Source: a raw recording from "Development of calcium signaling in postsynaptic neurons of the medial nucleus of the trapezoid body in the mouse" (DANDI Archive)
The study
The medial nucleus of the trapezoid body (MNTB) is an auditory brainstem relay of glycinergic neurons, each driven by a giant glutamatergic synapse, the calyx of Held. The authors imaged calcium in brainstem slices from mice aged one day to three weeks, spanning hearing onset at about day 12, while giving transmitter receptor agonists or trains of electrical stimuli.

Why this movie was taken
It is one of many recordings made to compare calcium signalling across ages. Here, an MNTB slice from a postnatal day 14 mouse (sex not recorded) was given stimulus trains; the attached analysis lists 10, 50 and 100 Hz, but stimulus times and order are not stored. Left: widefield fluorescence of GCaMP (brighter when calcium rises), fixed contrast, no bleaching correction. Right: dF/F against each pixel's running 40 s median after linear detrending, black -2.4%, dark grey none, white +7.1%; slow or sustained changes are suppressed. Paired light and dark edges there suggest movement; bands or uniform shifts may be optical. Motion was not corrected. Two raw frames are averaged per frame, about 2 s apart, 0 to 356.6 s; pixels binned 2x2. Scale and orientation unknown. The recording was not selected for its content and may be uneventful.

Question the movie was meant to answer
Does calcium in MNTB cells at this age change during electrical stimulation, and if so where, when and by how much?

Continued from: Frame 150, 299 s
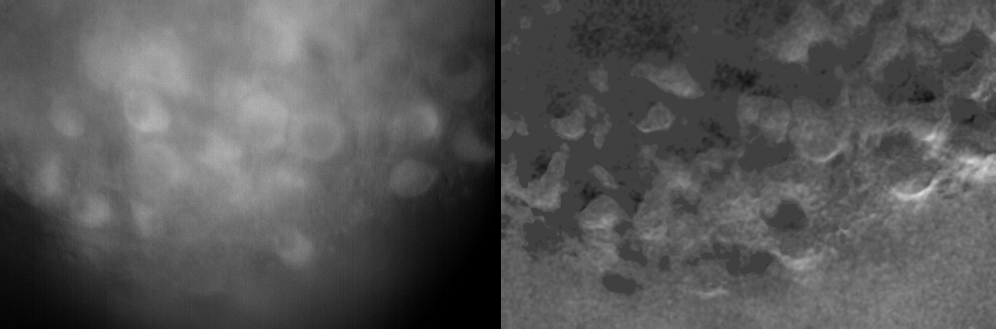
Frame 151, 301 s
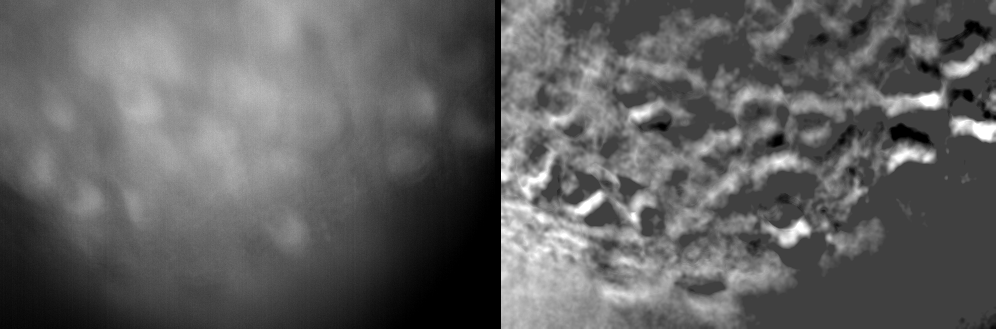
The slice makes its fourth and most abrupt lurch about 60 s after the third, again hiding any calcium response in the MNTB neurons. Within 2 s the lower edge cell moves about half a soma width away from the dim margin, while the crescent-shaped cell on the opposite side travels roughly 70% as far and more obliquely, so the tissue pivots or stretches as well as sliding. The ring-shaped cell almost dissolves into the haze and nuclear borders blur, suggesting defocus, motion during exposure, or both.

The somata that had seemed to fill at 299 s do not brighten further in place: their leading sides light up as the cells reach dimmer ground, while their former positions fall toward baseline. Calcium entry should instead raise the cytoplasm as it travels. The cell-poor margin loses its lift near the edge cells but brightens strongly at its far end, so retreating or defocused tissue haze contributes, on top of the same one-sided lift seen at the earlier events. The regular timing still suggests an external trigger, possibly stimulation.

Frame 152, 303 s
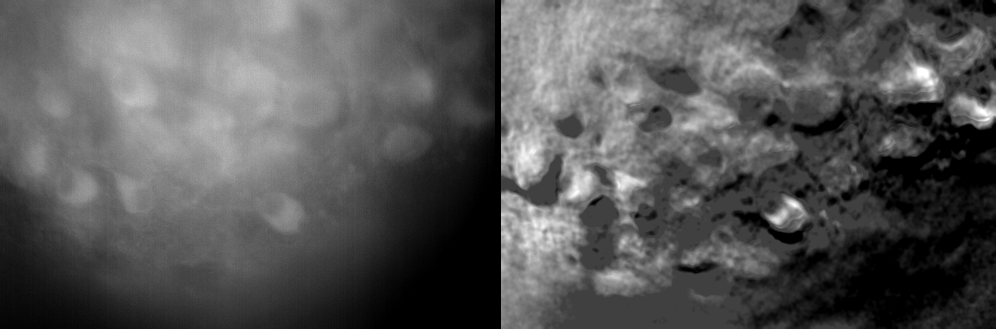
The slice keeps sliding away from the dim margin and partly refocuses, so the MNTB neurons are readable again but still show no calcium rise separable from motion. The lower edge cell and the soma nearest the margin each travel roughly another half soma width. The crescent-shaped cell opposite moves about 80% as far as the lower edge cell, so the slide remains somewhat uneven across the tissue. Nuclei and cytoplasmic crescents reappear, sharpest in the somata near the margin, and the ring-shaped cell re-emerges as a broad, blurred disc, so its fading was optical rather than damage.

Some somata now fill strongly in dF/F, as calcium entry could produce, but they have sharpened and moved onto dimmer ground, with dark bands on their margin-facing sides. The lower edge cell, though well displaced, rises only modestly. The margin beside the edge cells drops below baseline, as retreating tissue haze would predict, repeating 244 s. The broad lift in neuropil away from the margin could be haze or out-of-focus activity.

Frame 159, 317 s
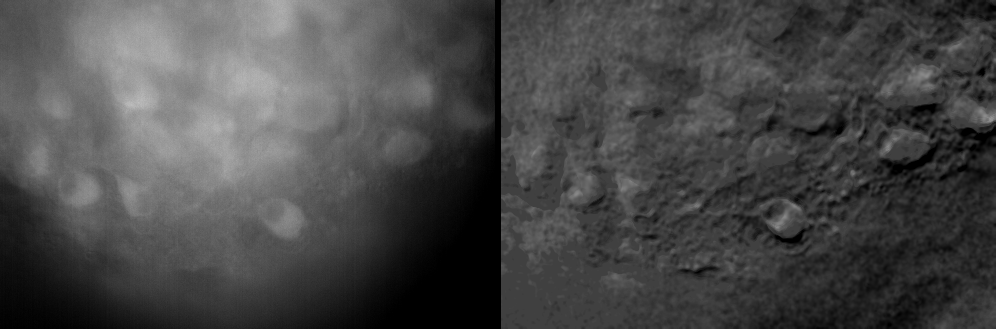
The slice reaches the end of its fourth lurch by about 305 s and then relaxes, with the MNTB neurons creeping back toward the dim margin and giving no calcium response separable from that motion. The soma nearest the margin recovers roughly a quarter of its width by 317 s, fastest in the first few seconds as elastic tissue would, and its nucleus and cytoplasm stay sharply defined, so there is no sign of swelling.

The crescent-shaped cell and its neighbours opposite the edge cells are the best candidates for calcium entry: at 305 s they stand out more strongly while nearby neuropil does not, and they fade over about 10 s, as GCaMP could. However, their margin-facing dark bands sharpen at the same moment and fade alongside them, and the below-baseline margin climbs toward zero meanwhile. Calcium clearance would not explain such opposite changes; returning tissue, refocusing and baseline adaptation would. The oval cell near the edge cells ends with a bright rim around a near-zero interior, again favouring displacement over cytoplasmic loading.

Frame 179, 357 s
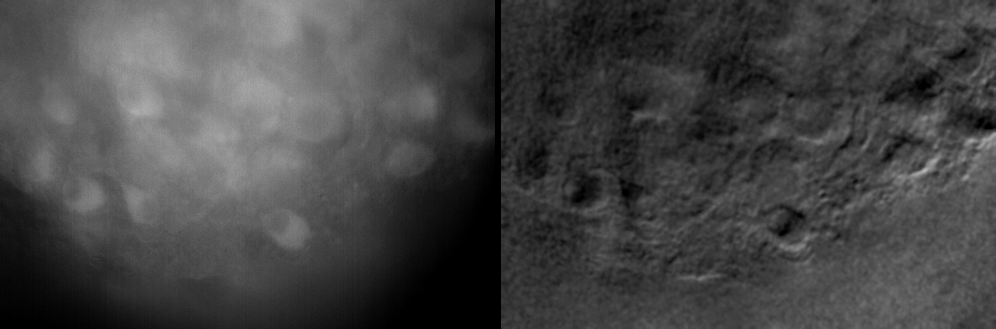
The slice keeps relaxing after its fourth lurch, and the MNTB neurons ride back toward the dim margin with no sign of a calcium rise. The soma nearest the margin and the lower edge cell each travel roughly a third of their width by 357 s, and the crescent-shaped cell opposite about a fifth, with nuclei and cytoplasm still distinct. Their margin-facing rims brighten as somatic interiors fall below baseline, which fits displacement, plus some bleaching, better than calcium leaving every cell.

dF/F lies flat from 323 to 337 s although the cells are drifting, because a centred median can track steady motion; the pattern emerges in the last 20 s, when that window runs out of later frames. The creep toward the margin is thus real throughout, while its visibility in dF/F depends on the baseline.

Four disturbances about 60 s apart suggest an external trigger, perhaps stimulation, but this recording ends without a resolvable response in a focused soma. Small or brief transients at this age remain possible beneath the motion.

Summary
MNTB principal neurons are glycinergic relay cells, each driven by a calyx of Held. Presynaptic spikes normally fire the postsynaptic cell, and calcium enters the soma mainly through voltage-gated channels, of several types at this age (PMC3289649), before buffers, pumps and mitochondria clear it. Here the sharply focused somata, many with GCaMP in the cytoplasm around a dimmer nucleus, showed no convincing calcium transient in 357 s. At 60 s one blurred patch rose about 0.4% above its surroundings, during a lamp-like field-wide lift. Four disturbances followed, at about 120, 180, 240 and 300 s. Each combined a rapid, one-sided fluorescence lift, strongest opposite the edge cells, with displacement of the slice away from the dim margin. The lift was largely complete before the displacement at 120 and 180 s, and began before it at 299 s. Displacement grew from about a fifteenth of a soma width to about an eighth, then most of a soma width by 244 s and roughly a full width by 305 s. The slice crept back between events, regaining about half the third displacement in a minute. Recorded fluorescence fell by about a fifth overall, probably mainly through bleaching. The somata remained recognisable, without obvious swelling, but their resting calcium cannot be judged.

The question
The movie answers the question only in part. A diffuse signal does rise at 120–122, 180–184, 240–244 and 299–303 s. In the first two events, where motion was small, it was about 1–1.5% around the edge cells and 4–5% on the opposite side, and decayed over seconds. Its timing and decay suggest stimulation and GCaMP in out-of-focus fibres, neuropil or cells, but this is not proven. Focused somata did not take part visibly: relative to their surroundings most changed by about 0.1% or less at 60–64 and 120–122 s, and at 182–184 s none clearly rose. The one focal candidate, the blurred patch, rose at 60, 120 and 182 s by about 0.3–0.4%; only the first stands well clear of variation elsewhere. At 240 and 300 s motion and refocusing make single-cell responses unreadable. Small, brief or sustained transients may be missed, and without stimulus times quiet stretches are not proof of non-response.

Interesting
1. The slice moved about every 60 s, mostly further each time, then relaxed. This probably reflects elastic tissue being pulled by an electrode or by perfusion; activity-driven swelling is less likely. The timing is convincing, the cause is not. Log the triggers, track inert beads, and repeat with tetrodotoxin, without current, and with perfusion stopped.

2. The lift gained more fluorescence in tissue than in the neighbouring margin and faded over seconds, so a plain veil of stray light fits poorly. Another slice of this study, from a seven-day-old mouse given 100 Hz, showed a larger lift almost confined to tissue that faded within about 8 s. Active fibres or deeper cells are the likelier source here, with moderate to low confidence; activity-dependent scattering, which lasts several seconds after afferent trains in hippocampal slices (PMC3585794), or a moving electrode could also contribute. The shared steps at 192 and 246 s are probably mostly illumination. Compare glutamate-receptor block, tetrodotoxin, a calcium-insensitive channel and confocal imaging.

3. Neurons differed at rest: some had bright cytoplasmic crescents, others were pale discs with thin rims. This could reflect expression, depth, nuclear size or cell health. The difference is clear, its meaning uncertain, especially as a soma near the margin gained a distinct nucleus as the tissue moved. Take z-stacks with a calcium-insensitive marker and a viability dye, then patch both types while stimulating their calyces.

